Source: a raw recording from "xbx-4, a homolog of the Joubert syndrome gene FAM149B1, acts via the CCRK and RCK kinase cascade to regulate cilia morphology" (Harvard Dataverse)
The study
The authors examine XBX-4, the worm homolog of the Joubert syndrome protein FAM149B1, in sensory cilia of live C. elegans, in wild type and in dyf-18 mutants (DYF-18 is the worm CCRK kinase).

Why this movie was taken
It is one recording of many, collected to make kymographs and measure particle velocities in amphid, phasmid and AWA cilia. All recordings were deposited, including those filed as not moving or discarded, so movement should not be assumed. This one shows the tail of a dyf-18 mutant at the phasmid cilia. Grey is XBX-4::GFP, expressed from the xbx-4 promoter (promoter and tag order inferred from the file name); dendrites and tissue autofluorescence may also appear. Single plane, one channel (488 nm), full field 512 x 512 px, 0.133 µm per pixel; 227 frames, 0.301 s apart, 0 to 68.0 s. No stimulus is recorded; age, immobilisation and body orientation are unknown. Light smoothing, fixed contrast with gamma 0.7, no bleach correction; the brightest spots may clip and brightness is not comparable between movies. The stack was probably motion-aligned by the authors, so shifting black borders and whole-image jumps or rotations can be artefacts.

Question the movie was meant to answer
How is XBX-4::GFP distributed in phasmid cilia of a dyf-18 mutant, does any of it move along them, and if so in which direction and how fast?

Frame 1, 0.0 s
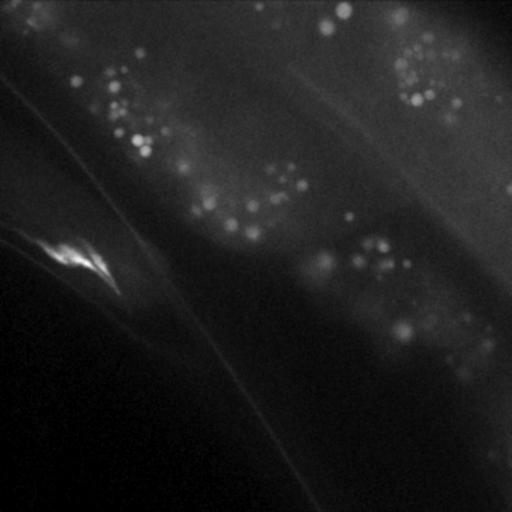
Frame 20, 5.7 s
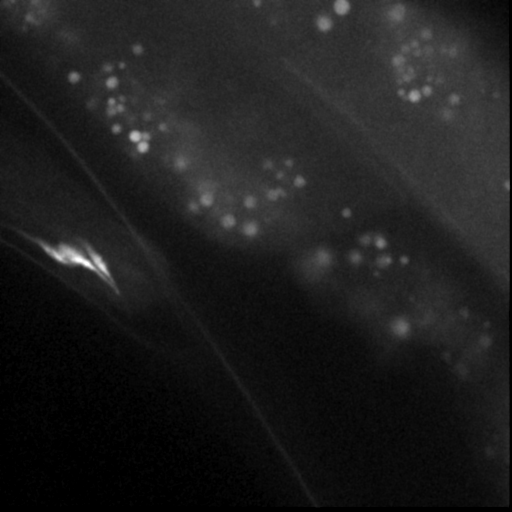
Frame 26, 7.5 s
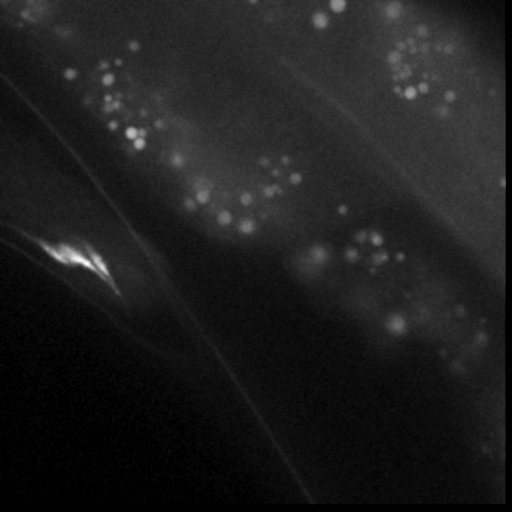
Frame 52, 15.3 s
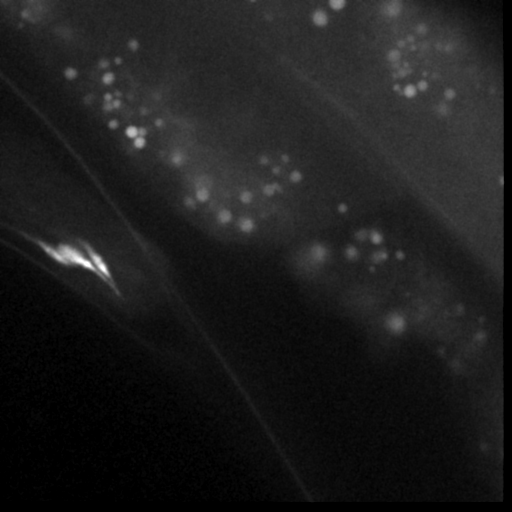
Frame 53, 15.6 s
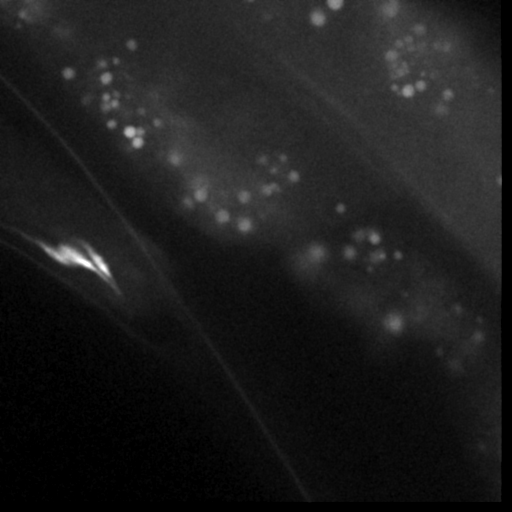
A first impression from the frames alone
XBX-4 patches move toward the tip at about 0.4-0.45 µm/s, close to the speed of kinesin-II alone. The frame-by-frame notes record faint patches moving one after another from base to tip, one followed for about 2.5 µm between 6.5 and 12.5 s. None was seen at the normal speed near 1 µm/s, and none returned. The contact sheets are too coarse to show the patches again. Established: in wild-type worm cilia, kinesin-II alone moves at roughly 0.5 µm/s and OSM-3 alone at more than 1 µm/s, with OSM-3 normally driving the distal segment. Loss of DYF-5, downstream of DYF-18, is reported to let kinesin-II enter the distal segment. Inference: the distal XBX-4 may ride trains that kept kinesin-II or lack active OSM-3, so it would be carried by the wrong motor and not simply slowed. This is one cilium and few patches, with no motor label.

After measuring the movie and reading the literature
Cilium protein creeps outward at uneven speeds
In one tail cilium of a worm lacking the kinase DYF-18, patches of the protein XBX-4 really do travel toward the tip, but six of eight measured track pieces moved at only 0.08-0.19 µm/s and two at 0.35-0.38 µm/s, so the speed does not show which motor carries them.

The two decisive tests are missing or inconclusive: no motor is labelled, and the wild-type speed comparison does not hold up under one common filter. What follows is therefore a finding about movement, not about its motor or its cause.

Phasmid cilia of this dyf-18 mutant hold most XBX-4::GFP in bright pools, with a thin dimmer stretch to the tip. The first reader saw patches moving outward there at 0.4-0.45 µm/s and suggested kinesin-II alone.

The outward movement is real. Kymographs show successive base-to-tip diagonals (16, 19). In frames 21-51 the summed signal along slanted lines is 7.6 at +0.3 µm/s and 2.0 at -0.3, about 1.2 after shuffling (19). It persists in unregistered frames while the cilium's tip and axis stay still (35).

The single speed is not. Of eight usable track pieces, two average 0.35-0.38 µm/s and six 0.08-0.19; seven of eight are faster in their second half (25). The chosen frames happen to hold one of the two faster patches. Against my reading, lag correlation beats its null at one of five positions in this movie (35), and bright pools also give high values near 0.1 µm/s, in both directions (19). Fast or returning tracks fainter than the planted 8-15% ones could be missed (19).

Each other movie gave one cilium. Among three dyf-18 movies, 158 repeats slow outward movement, with lag speeds rising from 0.16 to 0.44 µm/s, although its spectrum shows no rise; 150 is slow but weak; 153 is fast, 0.4-0.66 (24, 30, 35). Wild type 200 reads 0.4 then 0.7, and 231 reads 0.25-0.35, with no lag point above null. Those wild-type figures used a shorter time filter; with the same filter the raw peaks are 0.3 and 0.2, against 0.1-0.3 in the other mutants (24). Slowing by dyf-18 is possible, not shown.

I prefer ordinary outward transport, probably on IFT trains, at variable and often low speed. Kinesin-II alone would predict steady movement near 0.5 µm/s, which most tracks do not show; it is not excluded for the faster ones. A density front leaving the pool, or anaesthetised or unhealthy animals, remain open.

The record says the authors quantified XBX-4 velocities in this genotype (14); the paper was not readable (15). The nearest paper opened, PMC9391949, places DYF-18 above DYF-5 but measures no transport (26). By title only, reduced kinesin-2 speed in dyf-5 and CCRK control of kinesin-2 motility are known (32). What may be new is the slow exit from the pool, seen in some cilia. Imaging XBX-4 with OSM-3 and KAP-1 in more matched wild-type and dyf-18 cilia would decide it.

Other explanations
(a) Kinesin-II alone in the distal segment (first reader), about 0.15. For: A and B reach 0.50-0.55 in their second half, near the established 0.5 µm/s. Against: 6 of 8 tracks average 0.08-0.19; 0.4 is also seen in wild type 200 proximally; no motor imaged and the middle/distal boundary is unknown.
(b) A broad density front or crowding outside the pool rather than trains, about 0.3 (can coexist with the main reading). For: wide patches, slowest next to the pool, pools themselves fluctuate at +/-0.1 µm/s equivalents (19). Against: outward bias and, in 158, distal lag speeds of 0.30-0.44.
(c) Shear of two overlapping cilia, focus change or alignment, about 0.07. For: two cilia converge there, the upper one changes focus, brightness steps. Against: stationary tip and axis, same result without registration (35).
(d) Anaesthetic or poor health slowing transport, about 0.2. For: one genotype spans about 0.1 (150) to 0.4-0.6 (153), and WT231 is slow. Not testable here.
Not exclusive.

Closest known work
Nearest opened: PMC9391949: DYF-18 acts upstream of DYF-5 in cilium morphology and says loss of these kinases acts partly via IFT; no transport speeds and no XBX-4 imaging. PMC11412320 (opened passages, 32): Ccrk-Mak/Ick and IFT turnaround in vertebrates. PMC12237634 (opened passages, 38): review of DYF-5/CILK1/MAK at tip turnaround. PMC3555793 (opened, 31): in mouse cells MOK knockdown raises anterograde speed, MRK knockdown has no effect, so the sign is not general. PMC11217292 and PMC11593760 (opened passages, 21, 27): no XBX-4 speeds in the passages read.
Closer but not opened: PMC8692433 (source); PMC1855366 Burghoorn 2007, whose title says dyf-5 mutation affects docking and undocking of kinesin-2 motors and reduces their speed; Yi 2018 (Traffic), whose title says MAK and CCRK kinases regulate kinesin-2 motility in worm cilia (both titles in 32); Mul 2025, DYF-5 and train turnaround (title in 38; attempt 39 failed); PMC9407615 (attempt 37 failed). Seen as abstract opening only: PMC3555962, OSM-3 alone in the distal segment and faster in wild type (22). Left as possibly new: speed of XBX-4 by position in dyf-18 phasmid cilia, unless the source reports it.

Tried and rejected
Alignment as the cause (unregistered stack keeps the bias). Cilium sliding (35). Noise (shuffled frames, off-axis and cuticle lines, 19). Upper pool: no outward bias, slightly retrograde (19). Tracks C, G, J discarded (25). My own earlier wild-type contrast is weakened: unequal time filters in a check, flat wild-type spectra under the common filter in a check, no wild-type lag point above null in 35. Speeds at 0.07-0.1 µm/s are at the edge of the range, where the 5-s window covers under 0.5 µm, and retrograde values are raised there too (30).
Could processing have made it? The movie is a single plane, not a projection; 0.8 px smoothing, gamma (inverted before analysis) and author alignment do not create one-way diagonals, and 1-47 pixels clip, in the pool (2). Focus change in a single plane can alter brightness, and kymograph averaging across about 3 px can merge two converging cilia. Movie 150 is a mean of 3 raw frames, which does not affect speeds this slow. Frames 21-51 are an excerpt in which the faster patches dominate; the whole movie is slower.
Eight searches (17, 18, 22, 23, 28, 29, 33, 34) found no open paper with position-resolved XBX-4 speeds.

